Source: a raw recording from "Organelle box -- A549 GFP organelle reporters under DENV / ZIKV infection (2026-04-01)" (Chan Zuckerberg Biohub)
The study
Live A549 human lung adenocarcinoma cells, each well carrying one GFP-tagged organelle marker (SEC61B, TOMM20, EEA1 or CLTA), were filmed in 3D every 6 h on a spinning-disk confocal, uninfected or after dengue or Zika virus was added. For EEA1 there are 16 uninfected, 17 dengue and 17 Zika fields, from two wells per condition.

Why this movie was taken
It is one Zika field (well C5) of this systematic collection, made to compare organelles across conditions; it was not chosen for what it shows. Left panel: GFP-EEA1, marking early endosomes, as a maximum projection that may not span the whole cell depth (gamma 0.7; the brightest parts can saturate). Right panel: label-free phase of the same field, one plane, reconstructed from brightfield. Four frames, at 0, 6, 12 and 18 h after the first; filming began an unspecified few hours after virus was added, and the dose is not given. Scale 0.352 µm per pixel. No channel reports which cells are infected. Cells can move, divide or detach unseen between frames, and bleaching, drift and focus are uncorrected. The archive's predicted nucleus and membrane channels are not shown.

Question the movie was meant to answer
Do the distribution or brightness of GFP-EEA1, or the shape and number of the cells, change over 18 h in a Zika-exposed well, and does any change differ from uninfected or dengue fields?

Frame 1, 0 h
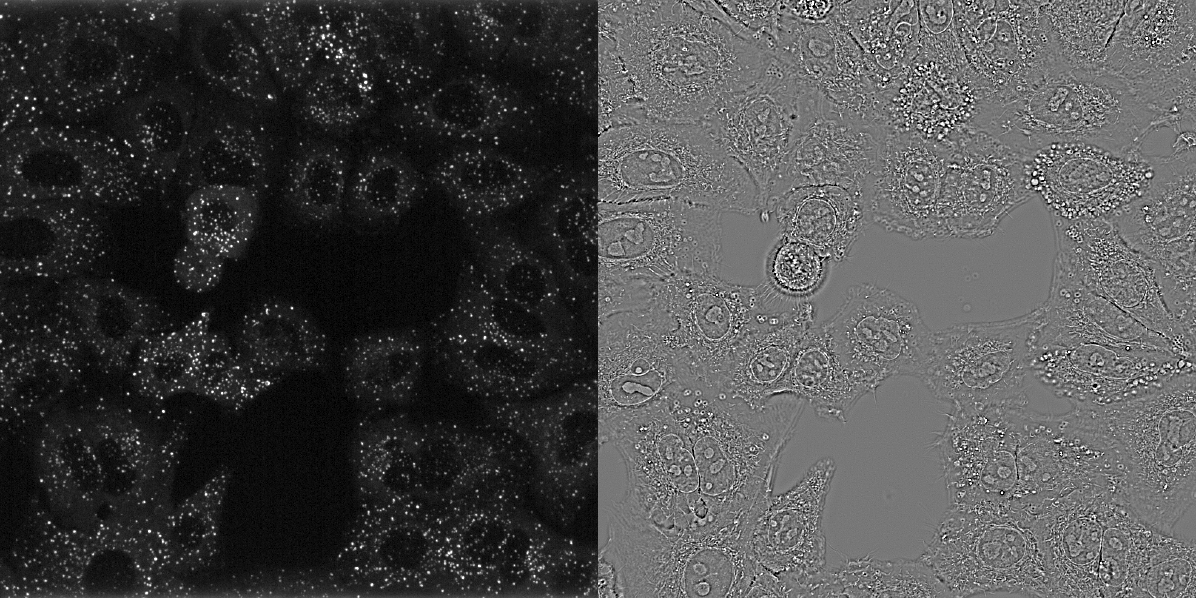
The living system is a sheet of A549 lung epithelial cells, which constantly internalise membrane and cargo. EEA1 cycles between the cytosol and early endosomes, where it binds Rab5 and the lipid PI3P and tethers vesicles for fusion. In other cells, Zika virus enters largely by clathrin-mediated endocytosis and passes through Rab5-positive endosomes [PMC7069030], then replicates on reorganised ER membranes [PMC7708840]. Because filming began hours after virus was added, much of the first wave of entry has probably passed, so the series mainly tests whether later infection alters the endosomes or the cells.

At this point the endosomal system looks intact: most cells hold many small, separate GFP-EEA1 puncta through the cytoplasm, over a faint cytosolic pool that leaves the nuclei dark. A few cells already differ. Two at the gap edge and a pair above them carry more marker, and the nucleated member of that pair crowds its brighter puncta to one side of its nucleus; another tight clump lies near the top edge. Expression, cell thickness or projection overlap could explain these as readily as infection. The other member of the pair is a compact sphere on retraction fibres with no nuclear hole in its cytosolic signal, so it is probably mitotic, though detachment is possible. Most other cells are spread, with clear nuclei and nucleoli, and border cell-free gaps. A few are packed with refractile granules, perhaps lipid droplets or vacuoles. None of this identifies infected cells.

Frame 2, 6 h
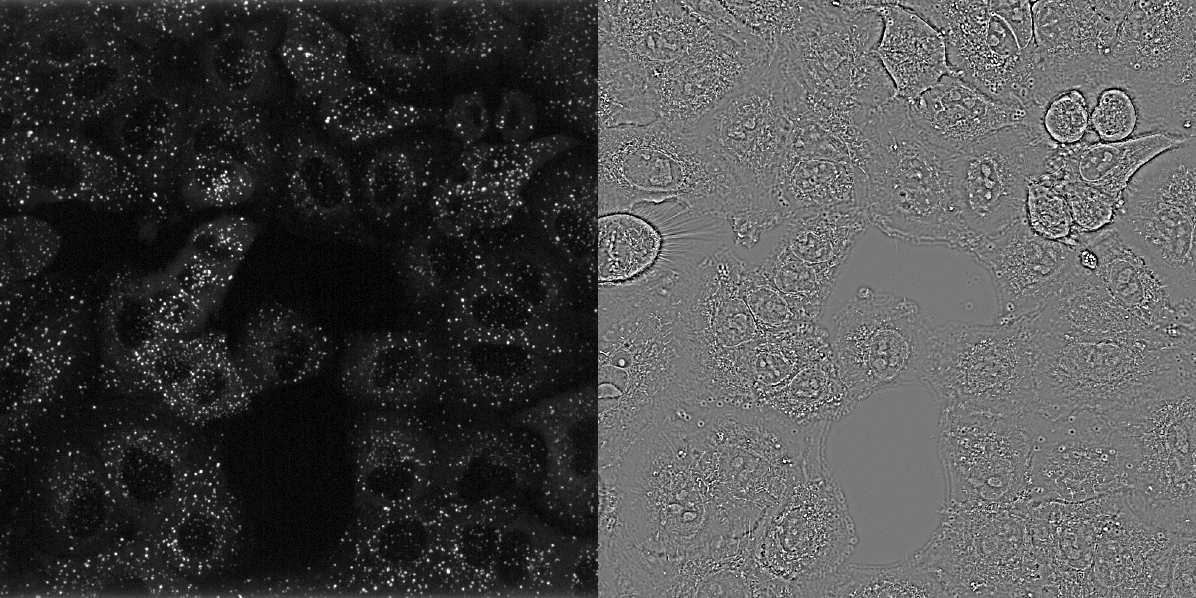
The sheet is still migrating and apparently proliferating, with no field-wide disturbance of its early endosomes. Cells have roughly halved the upper gap and narrowed the lower by about a fifth. Near the right edge, two matching round cells sit side by side, each with a dark, marker-excluding nucleus and only a few puncta, as expected of daughters that have just divided and rebuilt their nuclear envelopes. At the left edge, a large rounded cell anchored by retraction fibres is probably in mitosis, since its cytosolic GFP-EEA1 fills most of the cell without a clear nuclear hole.

Most cells keep separate, scattered puncta. In several brighter cells around the upper gap, puncta crowd beside the nucleus, as in one bright cell before. A second such group has appeared just below the round daughters, where two thick, rounded-up cells and an angular neighbour hold dense, bright puncta. Early endosomes travel on microtubules, so compact shape or recent division could gather them as readily as infection. The earlier sphere is no longer present. A chain of three bright nucleated cells, with another compact bright cell above it, now occupies the region of the former pair, which fits division of the sphere, but a 6 h gap prevents certain tracing. The heavily granular cells are no longer evident, so that state may be reversible, or those cells moved or detached. Nothing here is specific to Zika.

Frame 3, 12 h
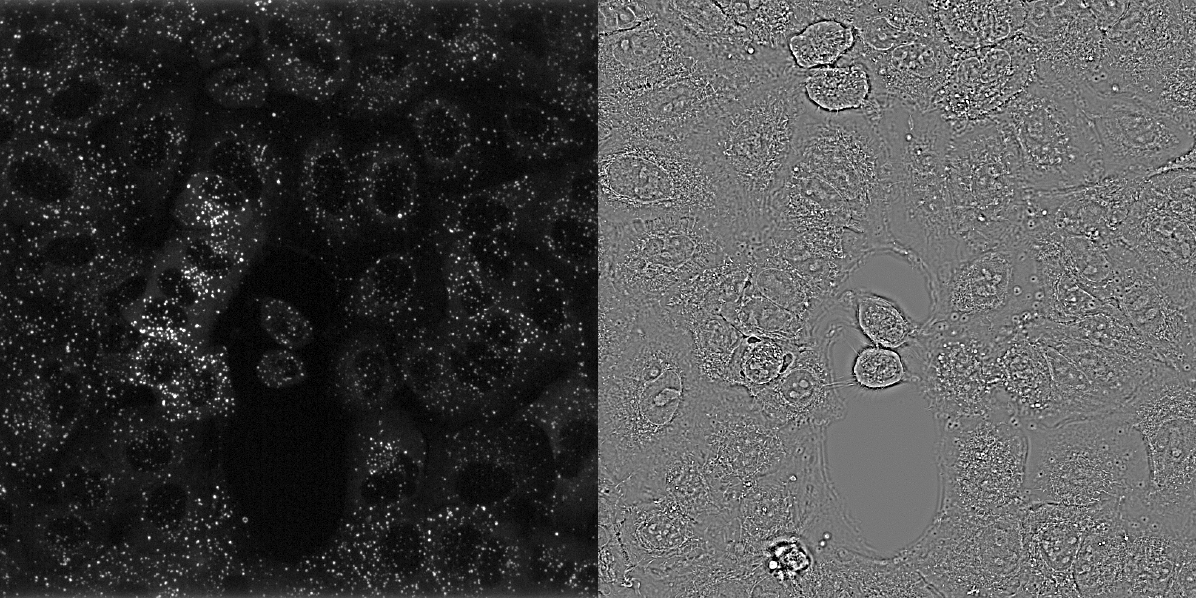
The sheet keeps dividing and spreading. One of the cells in the bridge between the gaps has been replaced by two small, matching round cells with scattered puncta, most simply its daughters. A second rounded pair at the top edge is probably also post-mitotic. The earlier pair near the right edge and the large sphere at the left are gone, with flat cells in their places, as expected if they respread after division. Neighbouring cells have narrowed the upper gap further.

Beside that gap, EEA1 puncta in the brighter cells are packed more tightly: the densest clump holds about a third more punctate signal than at 6 h, while single puncta in most of these cells are only slightly brighter and the cytosolic haze has not risen. This points to gathering of endosomes beside nuclei, or overlap in thicker cells, more than to a surge in marker. One of the bright cells is itself rounded, with clefts around it, which supports thickness as a contributor. A cell beside the lower gap also gathers puncta on one side of its nucleus, but most cells keep small, scattered ones. Infection is possible but untested. Some cells beside the bridge are again moderately granular.

One shrunken, highly refractile body at the lower edge, without matching bright GFP-EEA1, is probably a dying cell or its remains. A single one does not indicate widespread virus-induced killing.

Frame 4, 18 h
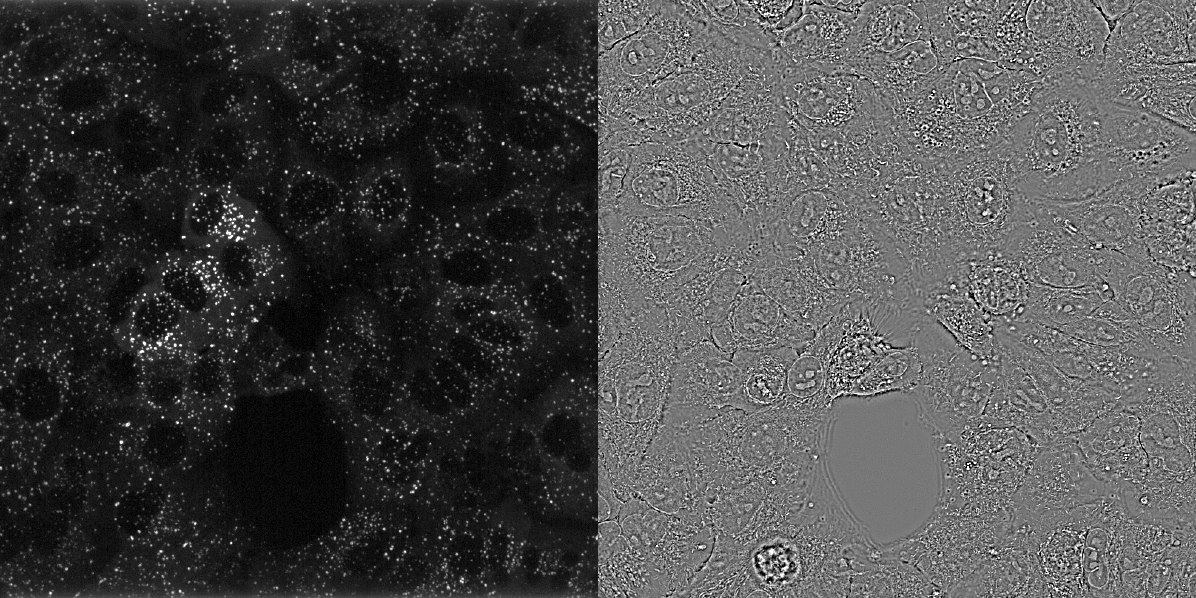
The sheet has essentially closed the upper gap, while the lower one has shrunk by about a seventh since 12 h to an opening roughly 40 by 50 µm. Where the round pair sat, a compact granular mass with a clear nucleus beside it has spread ribbed, ruffled protrusions and now forms the lower gap's upper border. It may contain one or both daughters, while another angular, granular cell lies farther along the former bridge; their ancestry cannot be traced. A marker-poor patch remains beside the ruffled mass and is probably thin lamella, since the phase image shows fine ribs there. The rounded pair at the top edge has also given way to flat cells, supporting the post-mitotic reading.

Early endosomes remain small and scattered in most cells. Four bright neighbours keep puncta crowded to one side of their nuclei, over a high cytosolic GFP-EEA1 haze, so strong expression probably contributes. Where the two lowest members of the bright cluster lay at 12 h, two nuclei are now surrounded by ordinary, sparser puncta. If these are the same cells, the bright, dense state is reversible, which fits flattening better than a fixed expression level. The refractile body persists as a compact granular sphere, without evident spread of death.

Over 18 h, migration and apparent division dominate. This field shows no sheet-wide endosomal collapse or killing, but that does not exclude infection: in another study, wild-type A549 cells kept their confluency for six days after low-dose Zika [PMC7349056].

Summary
A549 cells internalise cargo into early endosomes, where EEA1 binds Rab5 and PI3P and tethers vesicles for fusion. In other work, Zika enters through this compartment [PMC7069030] and then replicates on ER membranes [PMC7708840]. Here the sheet kept its endosomes while it moved and apparently divided, raising its cover of the field from about 88 to 97%. At 0 h most cells held small, scattered GFP-EEA1 puncta and bordered two large gaps. By 6 h they had advanced into both. Matched round pairs at 6 and 12 h, with flat or respreading cells in their places one frame later, suggest divisions completed between frames; the round cells still carried puncta. By 18 h the upper gap was closed or nearly so, while the lower one remained open. A few brighter neighbours crowded puncta beside their nuclei, one of them already at 0 h and most densely at 12 and 18 h, but two cells at the cluster's lower end looked ordinary by 18 h. One shrunken, refractile body, probably a dying cell, lay at the lower edge at 12 h, and a similar one at 18 h.

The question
Within this field, most cells keep small, scattered EEA1 puncta, with no sheet-wide clustering, loss or brightening: detected puncta stay at 41 to 44 per 1000 µm² of cell area, and typical signal over cells is steady. Bleaching, focus and saturation limit finer brightness claims. The exception is the bright cluster, where expression, thickness or infection could each contribute. Cells change shape mainly by spreading, rounding and respreading. Numbers probably rise, but cells were not counted and some may have crossed the field edges.

Five other fields from the collection show no obvious condition difference. Puncta density is 43 to 50 in two uninfected fields, 34 to 44 in two dengue fields and 38 to 43 in another Zika field, so this field lies inside the spread. Cells also cover more substrate over time in all of them, and round cells and refractile bodies occur without virus. Only the bright cluster stands out: its densest clump exceeds any in those five fields at 12 and 18 h. One field against so few cannot establish or exclude a Zika effect, and infected cells are unmarked.

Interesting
1. The bright cells stay together and carry dense, perinuclear endosomes, yet two positions in the cluster return to ordinary puncta by 18 h. They could be related cells with high GFP-EEA1 expression, thick cells that later flatten, or a local infection focus. The pattern is clear; its cause is uncertain. Staining for viral envelope or double-stranded RNA, with Rab5, total EEA1 and a cell-thickness measure, would separate these.

2. The two gaps begin nearly equal in area, about 2500 µm² each, but the upper closes or nearly closes, whereas the lower loses only about 40% and becomes smooth and rounded, with parallel ridges at 12 and 18 h. In other epithelia, concave edges favour purse-string movement and convex edges favour crawling [PMC12527913], so the lower edge may be held by actin cables with few protrusions. I am confident of the difference, not the mechanism. Faster imaging with an actin marker and myosin inhibition would test it.

3. Several cells are packed with refractile granules at 0 h; that state is much less evident at 6 h, and some cells are moderately granular again at 12 h. Uninfected fields also contain granular cells, so it need not reflect virus. Lipid droplets, transient vacuoles or departing cells are possible; a focus change could contribute. Confidence is low. Neutral-lipid and lysosome dyes, with frequent tracking in infected and uninfected wells, would distinguish these.

